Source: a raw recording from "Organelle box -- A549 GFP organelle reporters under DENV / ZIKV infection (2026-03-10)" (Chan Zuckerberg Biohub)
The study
Live human A549 lung adenocarcinoma cells, each well carrying one GFP-tagged organelle marker (NPM1, H2BC21, ACTB, SLC3A2 or G3BP1), were imaged in 3D every 6 h on a spinning-disk confocal. Conditions were Dengue virus, Zika virus and two uninfected replicate wells.

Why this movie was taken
It is one field of many in a survey of organelle markers and cell form under infection, and was not chosen for what it shows. It comes from well D4 (Zika virus), one of 16 fields with this marker; fields of a well may overlap and are not independent replicates. Left: GFP-tagged SLC3A2, marking the plasma membrane, as a maximum projection that may not span the full cell depth (gamma 0.7; the brightest parts can saturate). Right: label-free phase, one plane, reconstructed from brightfield. Only 4 frames, at 0, 6, 12 and 18 h after the first; filming began a few hours after virus was added, exact delay and dose not given. 0.353 µm per pixel. No channel reports which cells are infected. Cells can move, divide or detach unseen between frames. Contrast is fixed; bleaching, drift and focus are not corrected.

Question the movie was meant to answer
Do the plasma-membrane marker, cell shape or cell number change over 18 h in a Zika-exposed well, and do any changes differ from those in uninfected wells?

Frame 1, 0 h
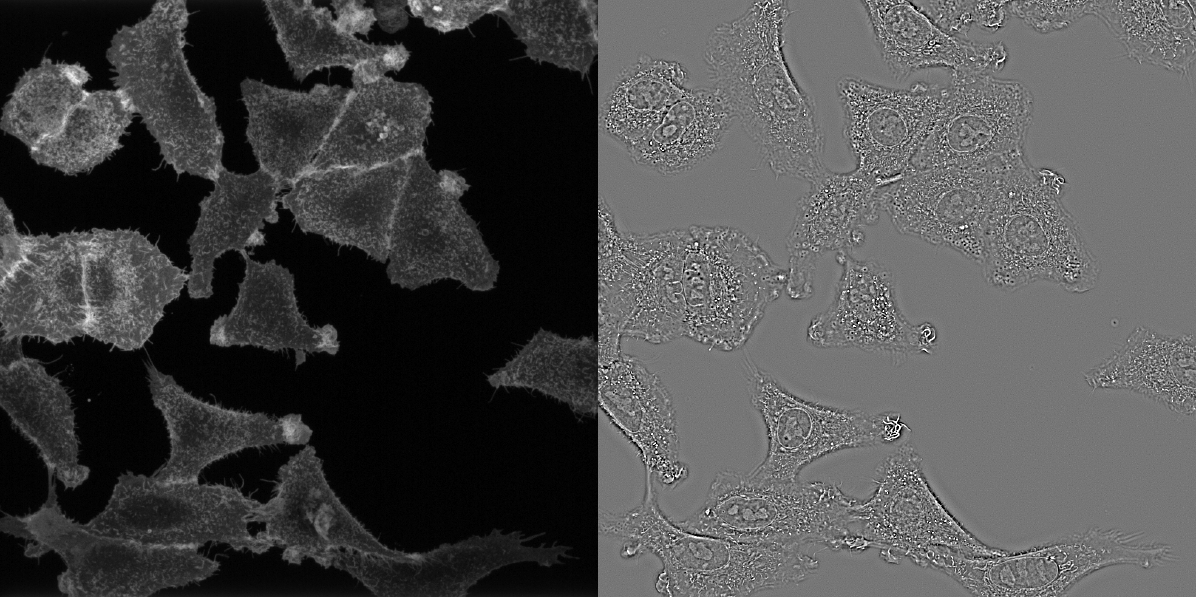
These A549 lung carcinoma cells display their surface through SLC3A2 (CD98 heavy chain), a single-pass glycoprotein known to escort amino-acid transporters such as LAT1 to the plasma membrane and to support β-integrin signalling. The GFP tag therefore outlines membrane used for nutrient uptake, adhesion and spreading. Zika virus typically enters by endocytosis and replicates on remodelled ER, so it could alter this surface indirectly, through glycoprotein synthesis, trafficking, or later rounding and detachment. The movie tests whether that happens over 18 h, although no cell here can be called infected.

At this point the cells look healthy: they are spread in small islands with ample free substrate, and phase shows intact nuclei with nucleoli in many of them. SLC3A2 covers their surfaces, picking out short microvillus-like projections and fine filopodia or retraction fibres at free edges. Contacts are brighter, probably because two apposed membranes stand edge-on there, though local enrichment is possible. Several cells carry bright, crumpled tufts at their tips, also folded in phase, which are probably ruffles or retracting ends. Cells differ in brightness, which may reflect expression or thickness. The bright pair sharing a straight border could be recent sisters, but no division is seen. Nothing yet looks clearly cytopathic.

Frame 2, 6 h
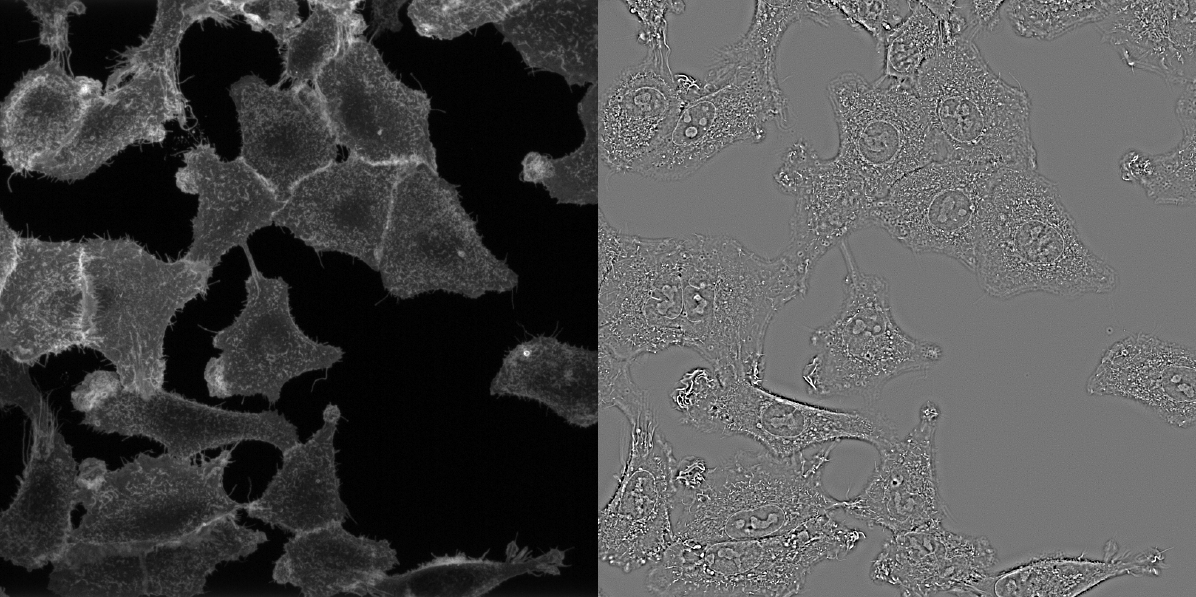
The cells are mainly migrating and remodelling their contacts, with no visible sign of virus-driven damage. In the bright pair, the inner sister-like cell has spread a broad arm to the spindle-shaped cell below and has met the cell above. Its surface is now dimmer and smoother, with fewer microvillus-like projections, probably because folded membrane was drawn flat: its footprint grew by about a quarter while its summed SLC3A2 hardly changed, and its partner stayed about as bright, so loss or bleaching is less likely. This would also fit daughters re-spreading after division.

The long cell that bridged the upper-left pair and the central island has pulled back toward its far end, leaving splayed retraction fibres and a trail of small fragments. The island's cell there has instead widened its contact with its neighbours, where a bright SLC3A2 seam now runs. Below it, a small cell stays joined by a thin strand, probably a retraction tether. Crumpled tufts have appeared, shrunk or shifted between cell ends, so they are probably transient ruffles or retracting tails. Nuclei and nucleoli remain clear in many cells, and I see no widespread rounding or detachment. Uninfected cells could do all this too.

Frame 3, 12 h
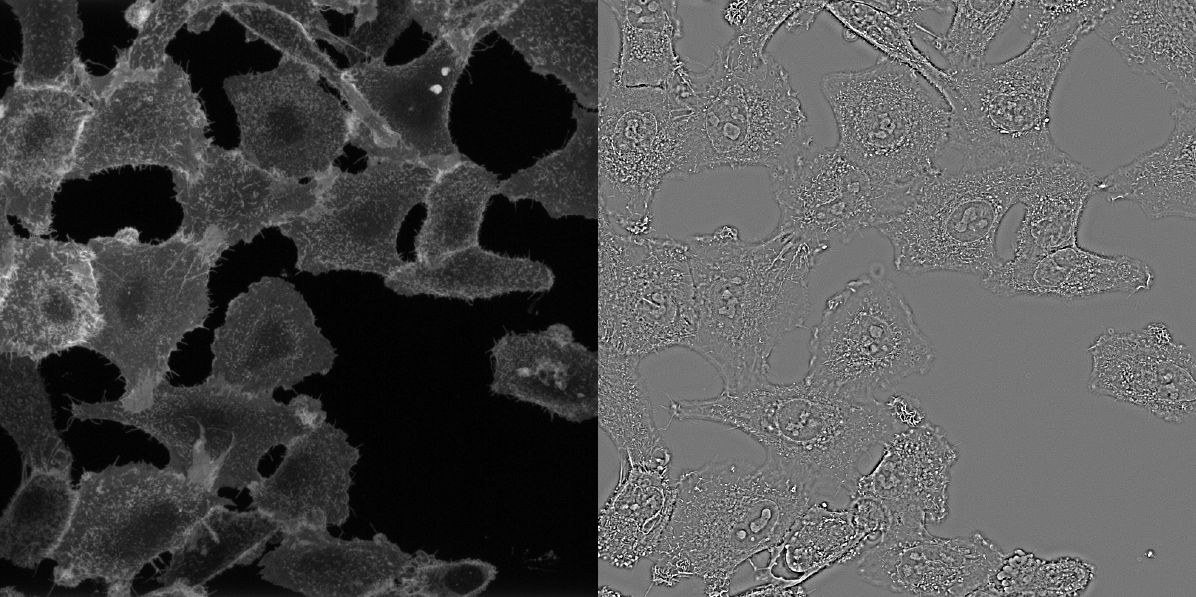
Most cells are still spreading, reconnecting and probably dividing, but the first compact, blistered cells have also appeared. The small tethered cell has let go of its strand, spread a broad, smooth-edged lamella and joined the spindle-shaped cell below; the tether's loss supports its reading as a temporary retraction link. The spindle cell's tufted end now tapers to a tail, again pointing to transient folding. The upper-left pair has spread to meet the central island, enclosing a cell-free gap.

Where the bright pair's inner cell reaches its neighbours, SLC3A2 forms brighter patches, probably because the membranes overlap. Its partner stays densely folded, so the difference between them persists.

At the central island's outer edge, two smaller adjoining cells occupy the place of one large cell, most likely after an unseen division, although migration could explain it. The isolated cell has larger, brighter central SLC3A2 patches, either surface folds or internalised membrane.

Along the lower edge, one small compact cell has a knobbly, bleb-like border in phase and a dark SLC3A2 centre, and another lies beside clear, sharply walled compartments. These could be early stress, but rounded, bead-rimmed cells also occur in uninfected wells, so nothing here is specific to Zika.

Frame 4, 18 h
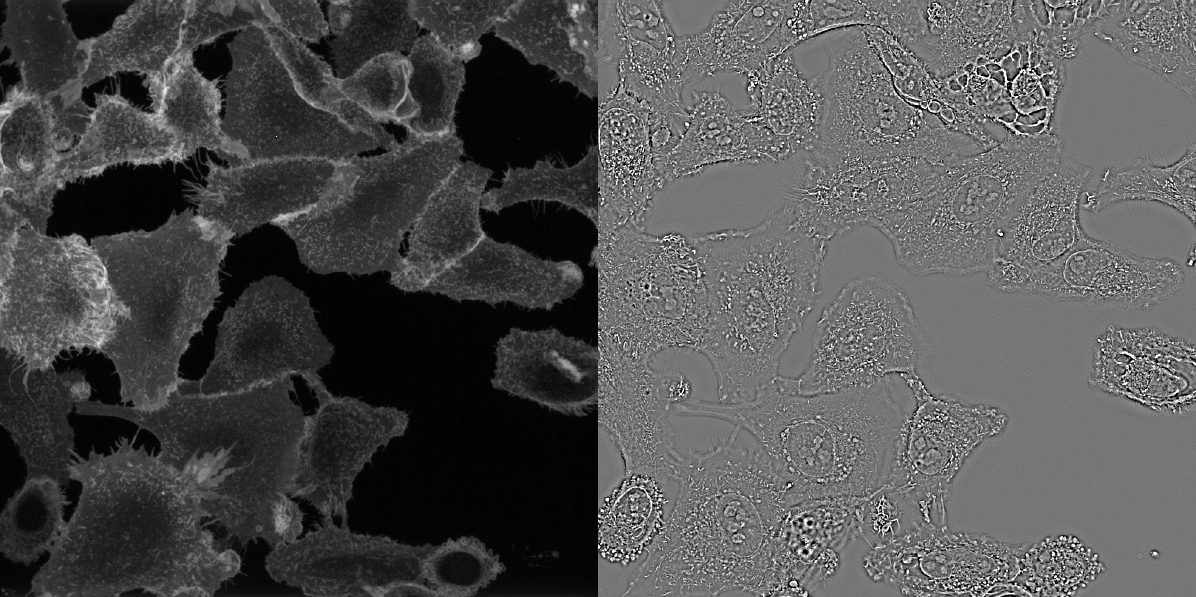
Most cells are still migrating, re-spreading and probably dividing, while rounding and blistering have become more conspicuous in a few. In the upper-left island, two smaller adjoining cells replace one broad cell; their dense microvillus-like SLC3A2 projections suit daughters holding spare membrane after an unseen division. Fine strands project into the gap where that cell had touched the central island, probably retraction fibres left as the contact opened. The bright pair's outer cell has gathered membrane into folds against its smooth partner, so their difference persists.

In the upper island, two compact cells lie where one spread cell had been, and phase shows a honeycomb of clear, sharply walled compartments around their nuclei. SLC3A2 marks the seam between the cells but not most compartment walls, and the compartments stay mostly inside the cells' outline, so they may be pockets in, under or between cells rather than outward blebs. Where a lower cell lay beside such compartments, phase now shows round, vacuole-like bodies, but SLC3A2 outlines no clear separate cell there; it may sit out of the imaged depth. Zika causes ER-derived vacuoles in other infected cells [PMC6971992], but SLC3A2 cannot establish that origin. The lower-left cell has rounded up with a beaded rim, and the small compact cell at the lower edge persists. Their dark SLC3A2 centres probably mean they rise beyond the projected depth. With most cells attached, a Zika effect remains unproven.

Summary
SLC3A2 (CD98 heavy chain) is known to carry amino-acid transporters to the cell surface and to support integrin signalling, so its tag follows membrane used for feeding, adhesion and spreading. At 0 h the A549 cells formed spread islands with brighter contacts, microvillus-like projections and crumpled tufts at some tips. By 6 h one cell of the bright pair had spread toward its neighbours, becoming smoother and dimmer, probably as folded membrane flattened, while a long bridging cell retracted and left fibres behind. A small cell hung from its island by a thin strand. By 12 h that cell had released the strand, spread and joined the spindle-shaped cell, while several tufts had vanished or moved. Two smaller cells replaced a large one at the central island by 12 h, and others did so elsewhere by 18 h, probably through unseen divisions. Compact or blistered cells first appeared at the lower edge by 12 h and were more conspicuous at 18 h. Cells covered about 50, 58, 66 and 71% of the field at the four times. Most remained attached, with SLC3A2 at their surfaces.

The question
The movie answers partly. Cell shape and contacts changed in every interval. SLC3A2 changed cell by cell: the spreading partner dimmed steadily while its neighbour stayed bright and folded. Field-wide, mean SLC3A2 per covered area fell only about 10%, and I see no general relocation; bleaching and focus limit that comparison. More cells occupy the field by 12–18 h, but division and immigration cannot be separated, and loss could be hidden.

Against three uninfected fields, spreading was alike: covered area rose by about 23 percentage points in each, and by 19–21 in this and two other Zika fields. Mean SLC3A2 changed by −3 to +22% in uninfected fields and by −10 to 0% in Zika fields, overlapping ranges. Rounded, bead-rimmed cells occur in uninfected wells too. Honeycomb-like walled compartments appeared by 18 h in all three Zika fields but I found none in the three uninfected fields. That is a candidate difference only: the Zika fields share one well and may overlap, and infected cells are not identified. Strong damage may simply be later, since a Zika replication cycle takes about 24 h [PMC9431523].

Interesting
1. Adjoining, possibly sister cells kept opposite surface states from 6 to 18 h, one smooth and dim, the other folded and bright. The smooth cell's footprint grew from about 1,160 to 1,960 µm² while its summed SLC3A2 stayed within about 11% of the start, which favours dilution by spreading over loss of the protein. The difference is clear; kinship is uncertain, and a projection only approximates total protein. Frequent imaging with a second membrane marker, and total SLC3A2 per cell from full-depth stacks, would test it.

2. At 18 h two compact cells in the upper island were surrounded by clear, walled compartments, and round vacuole-like bodies lay where a lower cell had shown compartments at 12 h. Most walls lack SLC3A2, so I lean weakly against surface blebs; fluid pockets between cells, injury or virus-linked vacuolation remain. Viral envelope or NS3 staining, an ER marker and a death dye, compared with controls, would test it.

3. The isolated cell's central SLC3A2 patch, faint at 6 h, became bright by 12 h and an elongated streak by 18 h. It may be folding its upper surface, internalising membrane or forming a seam with an overlapping cell; I lean weakly toward folding, since phase also shows folds. Optical sections and surface-only antibody labelling before permeabilisation would distinguish them.

